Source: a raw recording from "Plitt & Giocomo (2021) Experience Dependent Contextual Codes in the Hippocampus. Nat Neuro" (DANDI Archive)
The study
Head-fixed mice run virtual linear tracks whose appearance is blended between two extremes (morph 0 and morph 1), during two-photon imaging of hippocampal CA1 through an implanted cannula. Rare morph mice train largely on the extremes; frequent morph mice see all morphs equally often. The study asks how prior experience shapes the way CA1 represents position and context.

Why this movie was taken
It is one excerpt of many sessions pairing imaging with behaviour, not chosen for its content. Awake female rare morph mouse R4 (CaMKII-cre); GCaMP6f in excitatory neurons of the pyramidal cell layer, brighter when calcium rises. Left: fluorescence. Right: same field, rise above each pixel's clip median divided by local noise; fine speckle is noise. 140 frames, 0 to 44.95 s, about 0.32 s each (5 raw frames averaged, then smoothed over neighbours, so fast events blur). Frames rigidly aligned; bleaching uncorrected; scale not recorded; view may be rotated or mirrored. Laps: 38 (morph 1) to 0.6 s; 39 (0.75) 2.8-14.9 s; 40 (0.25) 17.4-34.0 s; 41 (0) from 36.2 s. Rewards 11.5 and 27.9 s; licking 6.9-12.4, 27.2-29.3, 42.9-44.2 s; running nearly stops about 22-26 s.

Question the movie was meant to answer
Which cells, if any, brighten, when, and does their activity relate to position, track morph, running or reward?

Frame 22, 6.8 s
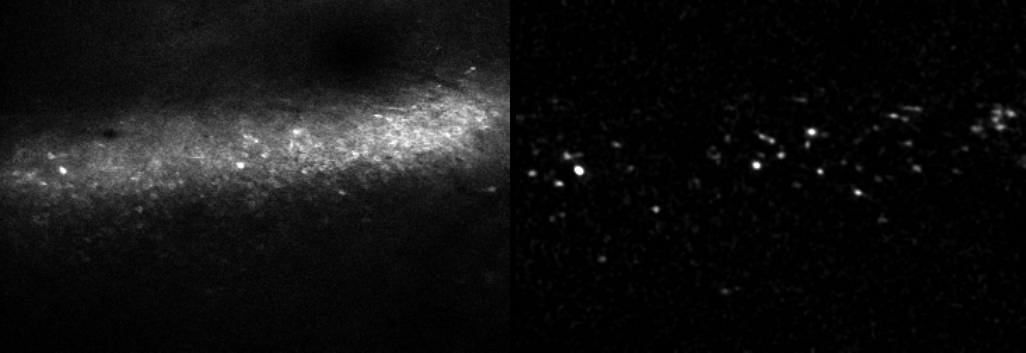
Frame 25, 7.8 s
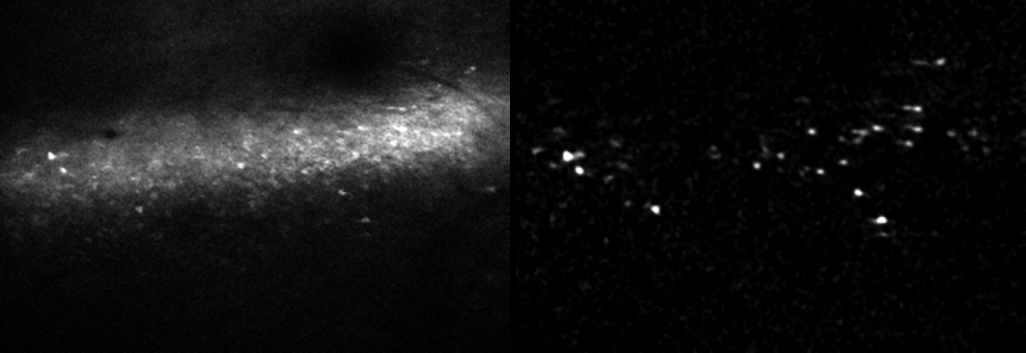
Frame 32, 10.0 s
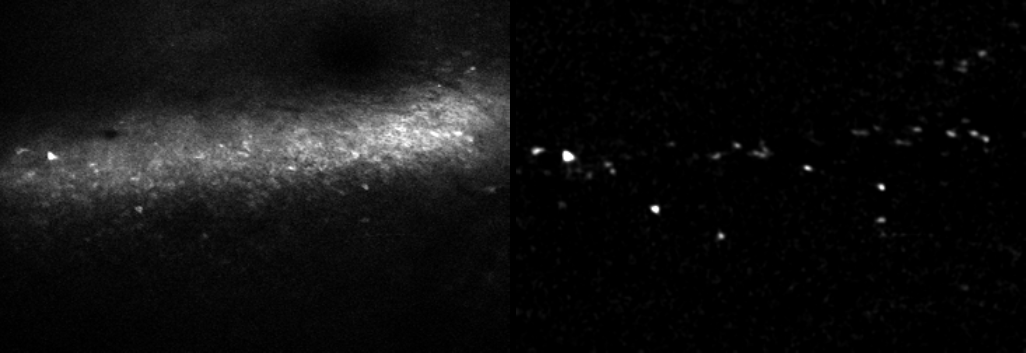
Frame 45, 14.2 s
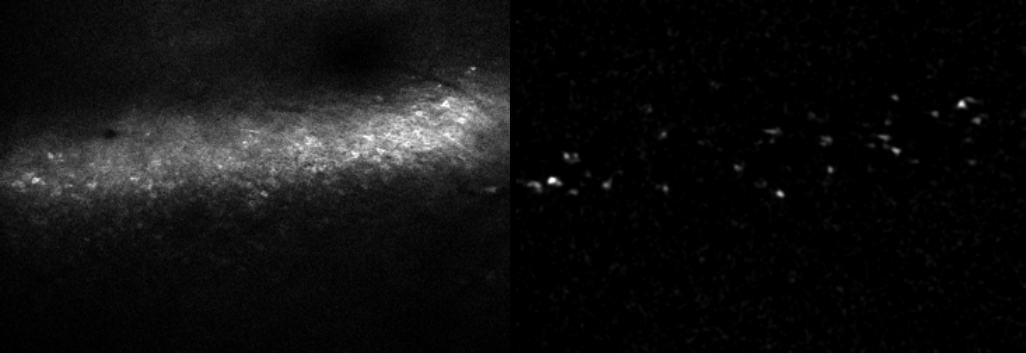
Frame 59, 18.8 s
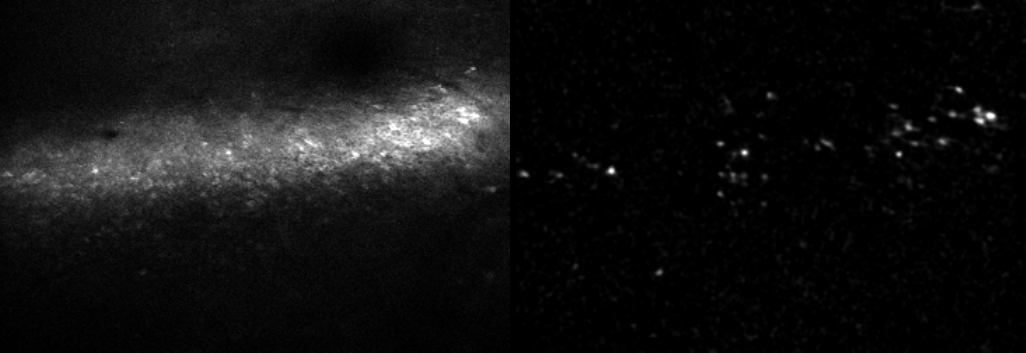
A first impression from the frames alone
A small set of approach/reward-zone cells may survive the morph change that replaces the end-of-lap cells. Seen: the notes identified one cell common to the pre-reward period of laps 39 and 40. By eye, two more sites coincide. The lower mid-band cell is bright at 6.8-7.8 s in lap 39, and again around licking and reward in lap 40 (26.8-31.0 s). A weaker cell near the dimmer end is visible at 10.0 s and again at 27.8 s. Yet the end-of-lap ensembles of these same two laps share no cells. Inference: remapping between 0.75 and 0.25 may be uneven, with cells near the anticipated reward region changing least. Established: reward-related CA1 populations can be more stable across contexts than ordinary place cells. The lower mid-band cell also fired before the pause, so its link to reward is doubtful. Two or three matches among many sites could also be chance.

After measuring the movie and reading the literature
One neuron fires near reward across track changes
When the virtual track's appearance changed, the mouse's active hippocampal cells were largely replaced, but one neuron peaked close to reward on three of four rewarded laps in two recordings, while evidence that a whole group of reward cells survives stays weak and rests on a few cells.

What cannot be tested comes first: with one lap per morph in this clip, morph, reward, licking and position cannot be fully separated, and the whole session was not available.

The observation holds for 3 of 3 named sites. The large soma, the weak crescent cell and the lower mid-band cell light the same pixels in laps 39 (morph 0.75) and 40 (morph 0.25). The lower mid-band cell also fires as the mouse slows at 157-193 cm, so it is not reward-locked. The end-of-lap ensembles share no cells.

The group idea is weakly supported. Four of 118 sites are shared between lick bouts, against 1.9 expected (P=0.09), and the excess depends on threshold. Same-position correlation is near zero or negative along the track, while the same measure gives 0.40-0.72 for lap pairs that do match, in R1 and R4. In favour, population similarity during licking is somewhat raised (P=0.033), but this disappears (P=0.36) without three cells. Lick preference also correlates weakly between the two recordings of this mouse (r=0.19; 0.16 without D). In the other animals' movies that allow the test, 0 of 2 show it, nor does R4's other movie.

The strongest single case is a cell the reader missed, D at (93,164). The other recording covers the same field. D's lap maximum falls within 1.2 s of reward on 3 of 4 rewarded laps, at 345, 243 and 345 cm for rewards at 360, 241 and 362 cm. It leads 183 sites in lick correlation across both recordings (family P=0.007 with shifts kept within laps). It is silent in the unlicked pause. Against it: the fourth rewarded lap gives only 0.17, no more than a rise between laps; three of five lick bouts in the other recording give nothing; and a cell with 3 of 4 such peaks arises in 10% of shuffles. Reward approach is inferred, not shown.

Averaging five frames and smoothing could blur order within about a second, so before or at reward is uncertain. The shown pixels saturate in A's largest event. A four-lap excerpt can make chance coincidences look like tuning. Motion is small.

Reward-relative CA1 cells that survive remapping are established by Sosa, Plitt and Giocomo (PMC12229899); goal-referenced cells are described in PMC12229891. What is left is a candidate example under lap-by-lap morphing. The source paper could not be opened.

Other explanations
1) Chance overlap for A, B, C: P 0.09-0.26, none at the strict threshold. Against: the lick block is raised (P 0.033), and lick index correlates between the two R4 recordings even without D (r 0.16, P 0.016-0.03). About 0.5.
2) Place field kept across morphs: fits A's onset (227 and 232 cm); against, A is flat (0.02) in the lap 41 lick bout at 234-276 cm. About 0.4 for A. For D, 345 cm twice and 243 cm once could also be two different fields for different morphs that happened to fall near reward; only one well-shifted reward exists. About 0.25 for D.
3) Slowing or immobility: C fires as the mouse slows; D and A do not fire in the pause (at most 0.09). About 0.1.
4) Licking motor signal: every clear D event has licking, but three short bouts give none. About 0.2.
5) Neighbouring cells, motion, halo: matching shapes, at most 0.1 px shift, surround-subtracted rises. About 0.05; a different cell at another depth in the other recording, about 0.1.

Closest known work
PMC12229899 (Sosa, Plitt, Giocomo 2025), opened: CA1 reward-relative cells keep their position relative to a moved reward within and across environments despite global remapping; proportion does not drop at the environment switch; membership is dynamic. Same: two-photon CA1, 450-cm virtual track, cells following reward. Differs: reward zones moved in blocks and distinct environments; here morphs change lap by lap, and only one cell is seen. What is left as new is this setting, not the phenomenon.
PMC12229891 (2025), opened: goal- and space-referenced CA1 place cells on a belt. Same: fields that shift with reward. Differs: tactile belt, no morphs.
Gauthier & Tank 2018 (PMC7023678), not openable; cited by both papers; a lead only.

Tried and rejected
Higher overlap by position bin or lick onset: not found. Reward plus or minus 1 s window: P=0.044 at threshold 6, 0.24 at 8, none shared at 12, over many windows; discounted. Cells above threshold in all 3 main bouts: 1, not D, expected 0.55. A in the other recording: rises of 0.1-0.22 only. B there: cut off at x=2, peak at 28.8 s, separate neighbour at x=11. Tests that favoured the group and are kept: lick block P 0.033, and lick index correlated across recordings (r 0.19, P 0.008; without D 0.16, P 0.016-0.03). Laps 40x41 similarity P 0.068. Papers on reward-cell overlap in this dataset: none found.

